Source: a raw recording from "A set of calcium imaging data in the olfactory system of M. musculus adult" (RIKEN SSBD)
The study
In vivo two-photon GCaMP imaging of sensory neurons, their axon terminals in olfactory bulb glomeruli, and mitral/tufted cells. The collection was made to compare activity during nasal airflow (natural breathing, artificial sniffing or continuous flow) and during odors at several dilutions.

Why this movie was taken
It is one trial of many, with benzaldehyde 1:2000 (odor and dilution inferred from the file label); a companion trial uses increased nasal airflow. The signal is inferred to come from mitral/tufted cell dendrites in glomeruli; GCaMP variant not recorded. Artificial sniffing, one cycle per 0.6 s (inferred). Both panels show the same 505 x 24 µm strip, 0.66 µm per displayed pixel. Top: gray fluorescence, lightly smoothed. Bottom: dF/F against the mean of 36-41 s, 4 µm blur: black no change, red +30%, yellow +80%, white +150% or more, blue -25%, cyan -50%. 253 frames, 0.111 s apart, each the mean of 3 scans, covering 36.0 to 63.9 s of a 70 s recording. Stimulus times are not recorded; onset near 43 s is inferred from sampled trials of the series, and the end is unknown. No motion or bleaching correction; detector offset not subtracted, so dF/F values are approximate.

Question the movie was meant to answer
Does fluorescence along the strip change during the odor trial and, if so, where, when and in which direction, and does it follow the sniff cycle?

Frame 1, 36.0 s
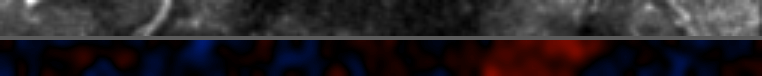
The strip crosses the glomerular layer of the olfactory bulb, where sensory neurons expressing the same odorant receptor converge on a glomerulus and release glutamate onto the apical tufts of mitral and tufted cells. Here GCaMP probably reports calcium in those tufts, driven by synaptic input and back-propagating spikes. Periglomerular and short-axon cells inhibit the same circuit, so an odor can raise calcium in some glomeruli and lower it in others. Each inhalation delivers a pulse of air and odor, and in other work many mitral/tufted cells fire in step with it, partly because sensory neurons also respond to airflow itself. Benzaldehyde will test how odor drive adds to, or overrides, that rhythm.

No odor is expected yet, but the circuit is not silent. One domain about 75 µm wide, the size of a mouse glomerulus, sits about 8% above its own pre-odor mean, locally up to 15%, while the tissue on either side shows only small, patchy deviations close to noise. Such a confined rise suggests the tufts of one glomerulus sharing input, perhaps at an active phase of the 0.6 s sniff cycle; a spontaneous burst would look the same in one frame. Elsewhere, brighter curved processes and neuropil show resting GCaMP fluorescence, not necessarily activity.

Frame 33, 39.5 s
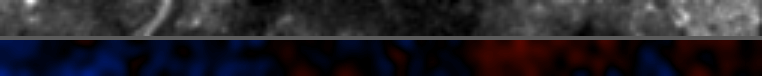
The tufts in the same glomerulus-sized domain are being driven rhythmically before the expected odor. Their calcium rises about 7-9% above the pre-odor mean and sinks 7-10% below it once every 0.60 s, with a peak on every cycle from 36.0 to 39.5 s. A single spontaneous burst decaying slowly would not repeat like this, and the period is that of the artificial sniff. The simplest reading is that each inhalation moves air over sensory neurons that feed this glomerulus, and that their glutamate release drives the tufts, without added odor. No airflow trace confirms the link, and background odor in the inhaled air could contribute.

At 39.5 s the domain is climbing again, at about 5%. Its two halves rise and fall together, as expected for tufts sharing one receptor's input.

Neighboring tissue carries far less of this rhythm. The stretch away from the ring-like structure and the tissue near the ring change by only a few percent, so nearly all of the visible airflow drive belongs to this one glomerulus. The broad slight dip now is within that variation, not clear inhibition.

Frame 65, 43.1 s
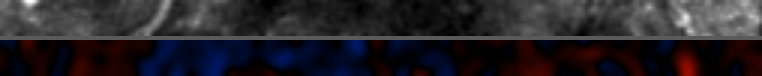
The tufts in the glomerulus-sized domain keep pulsing with the sniff period, with no odor response yet. Calcium peaks at 39.6, 40.2, 40.8, 41.4, 42.0 and 42.6 s, each time about 7-11% above the mean, and drops to 6-10% below it in between. The intervals stay within a few hundredths of a second of 0.60 s, far more regular than spontaneous bursting would be, which strongly supports pacing by artificial inhalation. Peak height varies only modestly from cycle to cycle, so the airflow drive is steady. At 43.1 s the domain is on its way up to the next pulse.

Beside the curved process, a patch about 50 µm wide has stayed on average about 3% below its mean since 41.3 s, with a faint pulse at the sniff period. Because this precedes the expected onset, slow drift or small brain movement is likelier than odor-evoked inhibition. The small spot now up about 20% lies on a bright, sharp-edged process, where slight movement could mimic activity; persistence would favor a real calcium rise.

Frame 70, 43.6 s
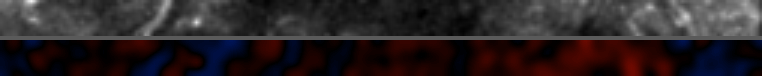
The tufts of the active domain go through one more sniff-timed cycle, as brief synaptic input would produce: from just above their mean at 43.1 s they rise to about 8% by 43.2 s, fall to about 6% below it by 43.5 s, and are rising again at 43.6 s. The peak comes 0.60 s after the last one, on schedule with the cycles before it.

The part beside the ring-like structure takes part more than before. Its calcium reaches about 10% at 43.2-43.3 s, roughly twice its usual fluctuation, then falls later and less than the domain's, only to its mean. Its tufts therefore probably belong to a neighboring glomerulus with different timing. This could be a first trace of odor input or a chance fluctuation with small movement; one cycle cannot say.

No sustained odor response has appeared. The patch beside the curved process rises about 5% above its mean at 43.3 s, just after the domain's peak, which bleaching cannot explain; weak shared airflow input or movement with each breath remain possible. The spot on the bright process fades by 43.4 s, leaving movement or a brief transient.

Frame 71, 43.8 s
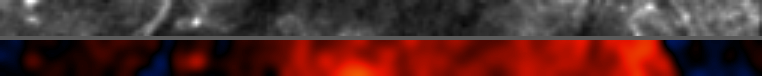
Mitral/tufted tufts across much of the strip are now excited together, probably by the first inhalation carrying benzaldehyde. Within about 0.1 s, calcium rises to about 20% above the pre-odor mean in most of the neuropil and 30% on the ring side, with one patch of dim neuropil near 45%. The rise spreads well beyond the glomerulus-sized domain, over about 270 µm, enough for several glomeruli. Near-simultaneous recruitment fits many sensory axons releasing glutamate on one inhalation better than slow spread from a single glomerulus.

The rise follows the one at 43.2 s by about 0.6 s, so odor drive may be adding to the sniff rhythm. An unusually strong airflow response could look similar; persistence through the next sniffs would favor odor.

The rise stops sharply just past the ring-like structure, suggesting a glomerular border. Tissue beyond stays slightly below its mean, with no clear new inhibition. Around the curved process the response is weak and patchy. Brain movement is an unlikely cause, because the bright processes barely shift while broad neuropil brightens.

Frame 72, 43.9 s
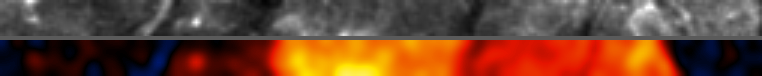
Benzaldehyde is probably driving separate glomeruli to different degrees, and the broad excitation now splits into compartments. In about 0.1 s, tufts in a stretch of dim neuropil roughly 120-130 µm wide climb from about 20% to 60% above their mean, locally above 90%, while those toward the ring-like structure reach about 50% and the airflow-driven domain between them only 30%. Sharp steps at both ends of the stronger stretch line up with dark gaps in the neuropil, as expected at glomerular borders. Its width fits one large glomerulus or two neighbors with similar receptor input.

The strongest rise lies away from the domain that pulsed before, and is many times larger than any earlier fluctuation in that stretch. The domain itself reaches about three times its earlier 8-10% pulses, which a stronger airflow pulse alone might explain. The contrast between them favors odor, though persistence is still untested. The neuropil itself brightens, so this is not just a large percentage on a dim baseline.

Tissue around the curved process and beyond the ring stays near its mean, with no clear new inhibition.

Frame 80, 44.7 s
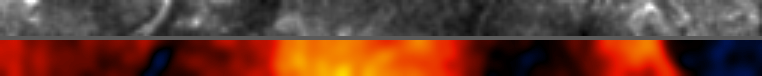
Benzaldehyde drive now looks sustained in two compartments, while the domain between them still rises and falls with single breaths. Tufts in the strong stretch peak near 44.0 s and again at 44.4-44.5 s, at about 80% on average and locally 110-120%, stay above 60% between, and hold about 50% at 44.7 s. This persistence favors odor over one strong airflow pulse.

Tufts in the 75 µm middle domain peak slightly earlier, near 43.9 and 44.3 s, at only about 30%, fall to about 15% between, and return to their mean by 44.7 s. The indicator can therefore fall quickly, so slow GCaMP decay alone probably doesn't explain the plateau next door. Their two peaks are only about 0.44 s apart, the first about 0.08 s late and the second as much early against the pre-odor rhythm, so stimulus onset briefly disturbs the timing of the response.

Ring-side tufts grow from about 55% on the first pulse to 80% at 44.4 s, locally 110%, and hold nearly 40% at 44.7 s. They probably belong to a separate, odor-responsive glomerulus. Tissue beside the curved process climbs from 43.9 s to nearly 20% at 44.5-44.6 s, a weak response that odor or airflow could produce.

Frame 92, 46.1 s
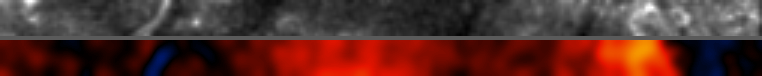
Benzaldehyde still drives both responsive compartments, but their responses now diverge. In the strong stretch, pulse peaks reach only about 45% at 45.1 and 45.7 s, little over half the first peaks near 80%, and troughs fall from about 40% to 22%. Ring-side tufts hold their drive better, with peaks near 65-70% at 45.0-45.1 and 45.6 s and about 37% between. Bleaching or a simple end of odor is therefore unlikely to explain the decline. Receptor adaptation, presynaptic inhibition of sensory axons or inhibition from local interneurons could do so; the movie cannot separate them.

The sniff rhythm has settled: the middle domain peaks at about 20% near 45.0 and 45.6 s, returns to its mean, and rises again at 46.1 s, 0.6 s apart. It is rising while the strong stretch is at its low point, supporting an earlier phase. Each of its pulses falls back fully, so airflow drive with little sustained odor drive could account for it.

Tissue around the curved process still pulses at about 5-17%, fading, and tissue beyond the ring shows no clear new inhibition.

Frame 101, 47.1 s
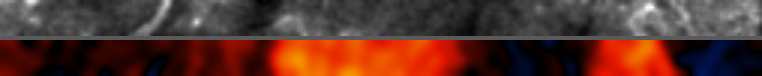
Benzaldehyde responses persist while three compartments pulse with the 0.6 s sniff period, at different depths and phases. Ring-side tufts peak at about 65% at 46.2 and 46.9 s, locally 85%, falling to roughly 35% between. With the peaks at 45.0 and 45.6 s, that makes four cycles near 0.6 s, continuing the pre-odor rhythm of the middle domain. This supports sniff locking, although no airflow trace confirms it.

Tufts in the middle domain peak at about 18-20% near 46.2 and 46.8 s and return to their mean each time, whereas the strong stretch peaks about 0.15 s later, near 46.3 and 47.0 s, from a raised floor of about 22-25%. Different receptor affinities, convergence or local inhibition could shape these delays and floors.

The strong stretch recovers to about 40-48% at its peaks, so its steep early decline has largely leveled off; inhibition that varies from cycle to cycle remains possible. Tissue around the curved process pulses weakly around a mean slightly above its baseline, and tissue beyond the ring stays slightly below its own.

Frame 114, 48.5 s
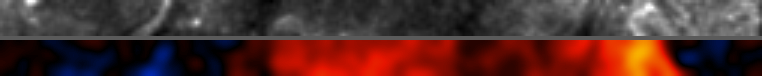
Benzaldehyde excitation continues as repeated pulses, and the two responsive compartments differ in how they hold their strength. Ring-side tufts peak at 47.4 and 48.0 s, at about 63%, fall to 31% between and at 48.4 s, and are climbing again at 48.5 s. This extends the 0.6 s rhythm and shows little loss of peak drive since 45 s. Tufts in the strong stretch reach about 40% at 47.5 and 48.1 s, half their first peaks, and sink to about 23%. Most of that loss came within the first two or three sniffs, and the peaks have changed little since. Receptor adaptation could do this: after 30 s of odor, glomerular responses in other work declined mainly through reduced sensory input (PMC4585128). Presynaptic or local inhibition of this glomerulus could also explain it.

The middle domain rises about 15% at 47.4 and 48.0 s and is rising again at 48.5 s, while the strong stretch is still at its floor, supporting its earlier phase. Its dips of 3-5% below its mean are shallower than its pre-odor troughs, so they are not odor inhibition.

Tissue around the curved process pulses close to its mean; its faint dips are too small to call inhibition.

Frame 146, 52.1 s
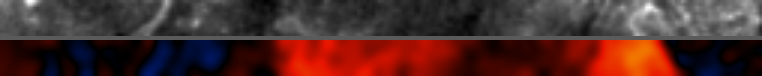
Benzaldehyde still drives the same two compartments about 9 s after the inferred onset, with no sign of new recruitment or shutdown. Six further pulses pass between 48.5 and 52.1 s, each near 0.6 s after the last. Ring-side tufts peak at about 62-72%, slightly higher toward the end, fall to about 30-35%, and end at the same sharp border. Tufts in the strong stretch swing between about 22% and peaks of 33-43%, close to their level at 48 s. This compartment has therefore settled on a plateau after its early loss, while the ring side has lost nothing, so fading odor delivery or bleaching shared by the strip cannot explain the difference.

The middle domain pulses between about 17% above and 3-6% below its mean. Its swing is close to the pre-odor one, raised by roughly 6%, as expected if airflow still supplies most of its drive and odor adds little. It leads the strong stretch by about 0.1-0.15 s and the ring side by about half that.

The weak dip beside and along the curved process is barely a percent or two on average, which favors small movement over glomerular inhibition.

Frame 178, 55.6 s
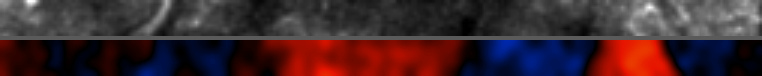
Benzaldehyde-responsive tufts stay excited until about 12 s after the inferred onset, far longer than the fast falls seen earlier would allow if this were leftover indicator signal, so odor input continues through most of this interval. Ring-side tufts even strengthen: their pulses from 52.3 to 55.3 s peak at about 75%, roughly 15% higher than at 48 s, over troughs near 40%. Slow facilitation in this glomerulus or weakening local inhibition could do this. The strong stretch drifts the other way, with peaks near 30-36%. The opposite trends argue against movement or brightness changes shared by the whole strip.

The compartments also keep their timing differences: middle tufts peak first, then the ring side, then the strong stretch, within about 0.15 s.

The last full pulse comes at 55.2-55.4 s. Ring-side tufts then fall from about 75% to 33% by 55.6 s, near the bottom of their usual range, and middle tufts to about 8% below their mean, just past their recent troughs. An ordinary trough remains possible, unless the fall outlasts the next sniff. Tissue around the curved process stays near its mean.

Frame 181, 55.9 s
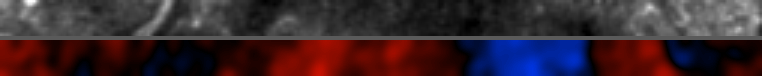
Mitral/tufted tufts are losing excitatory drive, and the ring-side glomerulus now falls lower than in any odor-period trough. Its calcium drops from about 33% to 13% above its mean within 0.3 s, fastest in the first 0.1 s, with no rebound. The strong stretch declines less in absolute terms, from 18% to about 13%, its lowest since the response began.

The next sniff pulse was due near 55.8 s, and the middle tufts show only a brief plateau there before sinking to about 15% below their mean, past their pre-odor troughs of about 10%. Because their baseline includes sniff-driven activity, a missed or weaker inhalation could lower them without active inhibition. Odor ending, or inhibition from local interneurons, could also contribute; whether pulses return at the next sniff should help separate these.

Tissue around the curved process is flat or patchily raised, so the fall is not a dimming of the whole strip.

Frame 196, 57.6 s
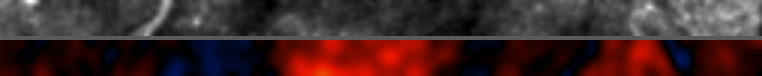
Mitral/tufted tufts pass through about 1.5 s of reduced activity and then begin to recover, with small sniff-timed pulses running through the dip. Middle tufts average about 19% below their mean at 56.15 s, locally 25%, their deepest level so far. They then rise at 56.4-56.5, 57.0 and 57.6 s, each peak higher than the last, and sink to about 16% below at 56.7-56.8 and 57.4 s. The rhythm fits the 0.6 s sniff, so a single missed inhalation explains the dip less well than weakened drive or inhibition lasting several sniffs. Odor ending, followed by inhibition or adapted sensory input, could do this. The recovery argues against bleaching.

The ring side and the strong stretch both fall to about 7% above their means near 56.2 s and climb again to about 16-19% by 57.6 s. For the stretch that is half its late odor peaks; for the ring side less than a quarter. Lingering odor or rebound from inhibition could explain this return, since no stimulus record fixes when odor ends.

Tissue beyond the ring, flat or slightly low until now, rises about 7-10% in pulses from 56.4 s, perhaps released from weak inhibition, though a small focus shift could also do this. Tissue beside the curved process keeps its weak dip.

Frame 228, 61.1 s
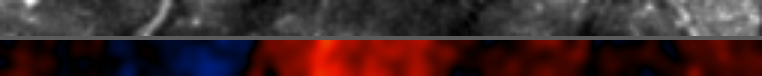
The glomeruli settle into a weaker, uneven state: middle tufts regain their airflow rhythm, ring-side tufts lose what remained of their excitation, and the strong stretch stays excited. Middle pulses grow from peaks of about 2% at 57.6 s to 5-9% by 58.2-58.8 s and 12% by 60.0-60.6 s, with troughs near 10% below the mean. That full pre-odor swing returns over about 2 s, as if inhibition lifts or adapted sensory input recovers.

Ring-side tufts reach about 25% at 57.7 s, hold 12-20% until about 60.2 s, then slide over the last second to near their mean, with only small pulses. The slope is gradual and spans several sniffs, so it is not one trough.

The strong stretch keeps about 15-24%, with one narrow strip near 30% or above. Lasting 3.5 s, this makes a brief rebound less likely than lingering odor, slow tuft depolarization or drift in its baseline.

Tissue beyond the ring stays about 9% above its mean. The faint dip beside the curved process waxes and wanes with the sniff without spreading, so inhibition there remains unproven.

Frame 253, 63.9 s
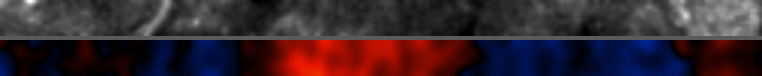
The middle glomerulus is back to its pre-odor behavior, while the two benzaldehyde-responsive compartments end the recording in opposite states. Middle tufts peak about 12-13% above their mean at 61.2, 61.8, 62.4, 63.0 and 63.6 s and sink 5-9% below it in between. That is the same 0.6 s rhythm and nearly the same phase as before the odor, so the airflow drive kept its timing through the whole trial.

Ring-side tufts stay within a few percent of their mean, then sink about 8% below it by 63.9 s, locally 13%. Their odor drive has probably ended, perhaps with lingering inhibition or adaptation, though a fall this small could also be slow drift.

The strong stretch averages about 18%, touching 26% at 61.9 s, with only weak pulses left. Lingering odor, slow depolarization or baseline drift could sustain it.

Tissue beyond the ring remains about 8% up. Tissue beside the curved process dips and recovers with the sniff, arguing against bleaching; breathing movement or weak airflow-linked changes remain possible.

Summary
In olfactory bulb glomeruli, sensory axons excite mitral/tufted tufts, while local interneurons restrain both; GCaMP here probably reports tuft calcium. Before odor (36-43.6 s), one 75 µm domain, probably a glomerulus, rose and fell by about 9% around its mean every 0.60 s, likely driven by airflow. At 43.8 s excitation appeared almost together across about 270 µm, then separated into compartments. A stretch of 120-130 µm, one or two glomeruli, averaged about 80% at 44.0-44.5 s, locally 110-120%, and ring-side tufts about 80% at 44.4 s. The middle domain between them peaked at about 30%, then pulsed from its mean to 15-20%. All three pulsed every 0.6 s until 55.3 s. Ring-side peaks stayed near 65% and grew to about 75%, while those of the stretch halved within about two sniffs, then held at 30-48%, perhaps through adaptation or inhibition. From 55.4 s drive fell, and middle tufts sank about 19% below their mean at 56.15 s, with weak pulses, then recovered over 2-4 s. By 63.9 s ring-side tufts were about 8% below baseline, but the stretch remained about 20% above.

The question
Yes for the changes and the rhythm; the cause is inferred. Increases begin at 43.8 s and last to about 55.4 s in two compartments with sharp borders. The middle domain shows mainly pulses, then a decrease from 55.6 to about 57.5 s. In the companion trial with increased airflow, also read as starting near 43-44 s, the middle domain pulses similarly, to about 24%, but the stretch rises only to about 16% and the ring side not clearly. Odor is therefore the likely cause of the two large responses, while airflow can account for most of the middle one. Without stimulus times or a blank trial this is not proven. Changes near the curved process after the first few seconds are too small to call inhibition. The response follows the sniff period closely: twelve pre-odor pulses fit a 0.60 s clock to within about 0.02 s, and after the odor the pulses return to nearly the same phase. Without an airflow trace, locking to inhalation itself is still an inference.

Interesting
1. Neighboring compartments peak at different sniff phases: during odor the ring side follows the middle domain by about 0.06 s and the stretch by about 0.13 s, averaged over 17 cycles. Receptor affinity, input timing, inhibition or slower calcium decay could set this. A different tufted/mitral mix is less compelling, because their inhalation timing overlapped broadly in other work (PMC6597857). Moderately sure, since frames are 0.11 s apart. Faster imaging with an airflow trace, over many odors, would test it.

2. The two responsive compartments adapt and end differently: the stretch loses peak height within two sniffs yet stays raised to the end, while the ring side strengthens slowly and then returns to baseline. Receptor adaptation, presynaptic inhibition or lingering odor could contribute. The difference is clear in this trial; the cause is not. Simultaneous imaging of axon terminals, with GABA-B blockade and timed odor, could separate these.

3. The middle domain dips as odor drive wanes, while small pulses continue. In the airflow companion it also sinks after about 55.5 s, by only 4-5% on average and with its pulses nearly full, so part of the dip may come from the airflow change at stimulus end. The deeper dip and weaker pulses after odor could be inhibition or adapted input. The dip is fairly sure, inhibition only possible. Repeated trials, blank-air trials and interneuron silencing would test it.

